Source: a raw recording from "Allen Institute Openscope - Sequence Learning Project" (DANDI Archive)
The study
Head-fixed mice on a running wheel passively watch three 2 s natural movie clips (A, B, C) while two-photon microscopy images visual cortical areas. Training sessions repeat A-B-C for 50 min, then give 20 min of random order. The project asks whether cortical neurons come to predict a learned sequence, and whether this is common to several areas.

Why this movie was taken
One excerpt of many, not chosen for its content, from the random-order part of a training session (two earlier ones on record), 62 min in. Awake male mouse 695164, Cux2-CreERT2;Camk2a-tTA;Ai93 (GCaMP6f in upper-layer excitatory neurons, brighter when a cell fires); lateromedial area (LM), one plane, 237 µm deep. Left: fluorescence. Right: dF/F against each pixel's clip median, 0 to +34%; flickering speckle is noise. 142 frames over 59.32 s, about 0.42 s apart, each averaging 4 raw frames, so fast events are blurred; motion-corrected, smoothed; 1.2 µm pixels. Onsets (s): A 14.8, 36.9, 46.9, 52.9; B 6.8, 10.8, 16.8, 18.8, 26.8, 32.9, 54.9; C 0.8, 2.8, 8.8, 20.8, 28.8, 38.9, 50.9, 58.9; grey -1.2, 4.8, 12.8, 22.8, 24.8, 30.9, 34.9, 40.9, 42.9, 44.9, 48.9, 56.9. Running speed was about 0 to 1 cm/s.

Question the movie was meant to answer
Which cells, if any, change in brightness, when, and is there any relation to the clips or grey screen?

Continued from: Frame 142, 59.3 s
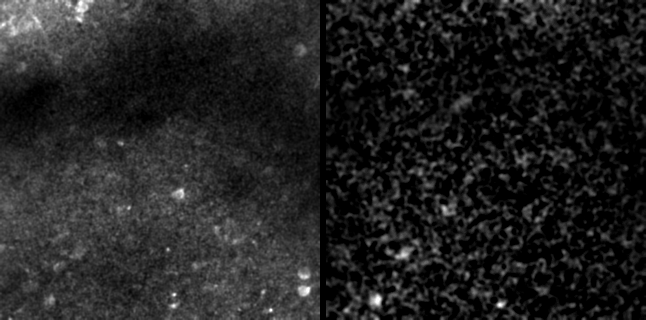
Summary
Layer 2/3 excitatory neurons in LM combine V1, local and feedback input and fire sparsely. Over this minute, small and changing sets of them brightened, mostly for about a second or less, above a largely quiet background. One lower-left soma fired 0.4 to 0.9 s into seven of the eight showings of C (3.4, 9.3, 21.5, 29.4, 39.5, 51.3 and 59.3 s), by about 15 to 75%, and in no other stimulus. A second site near it followed C in at least six showings.

A lower-border neuron fired only around grey, with bursts from 25.2, 31.1, 36.2, 41.2, 43.8, 50.1, 57.2 and 58.5 s. Other cells were not selective: the far upper-left process and a branched lower-right cell (21.0 and 29.0 s) fired in several stimuli, and the far upper-left soma (2.9, 5.0 and 40.8 s), the cell above the central neuron (6.7 s) and the right-edge soma (23.6 and 52.2 s) showed no fixed timing.

Structures that did not fire kept their sharpness throughout, so movement in depth is unlikely to explain these events.

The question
Answered in part: some cells do relate to the stimuli. The lower-left soma responds to C: seven of eight showings against none of 22 others, a match that shuffled stimulus labels, tested over the whole field, did not reach in 1,000 tries. The same two sites also favoured early C in two earlier sessions of this mouse, one of them before any A-B-C training, so the preference need not be learned. The missed or weak showings fit cortical responses to movies elsewhere, which are brief episodes, steady in timing but variable in strength [PMC8397750]; small spike bursts also often go undetected in this mouse line [PMC8060029].

A patch below the vessel shadow is a weaker candidate for A: clearly raised in two of four showings here (37.0 and 47.5 s), perhaps in a third, and strongly in several A showings of an earlier session. No reliable B response appeared. The lower-border neuron averaged 22% above baseline in grey and near zero in clips, though it was silent before about 25 s. Prediction cannot be judged in random order.

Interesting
1. All eight bursts of the lower-border neuron began in grey, from the period at 24.8 s onward but not before. Release from clip-driven inhibition could explain this, as could a slow change in arousal. At least one burst ended before the next clip, at 46.7 s, so clips do not always end them. Moderate confidence in the bias, low in its cause. Test: align the whole session to grey onsets, pupil size and running, with shuffled stimulus times.

2. The C-responsive soma fires near the same moment with a strength that varies several-fold. Gaze, arousal or a failed spike could cause this. Moderate to high confidence in the response, low in the source of its variation. Test: whole-session average at the full frame rate with eye tracking, and shuffled clip frames to find the effective passage.

3. Processes often dimmed before their putative parent somata, as at 41.2 s in the far upper-left neuron and at 52.6 s at the right edge, where the same process had lit with the same soma at 23.6 s. Faster dendritic calcium clearance would explain this. Moderate confidence. Test: correlate soma and process at the full frame rate and trace filled neurons.

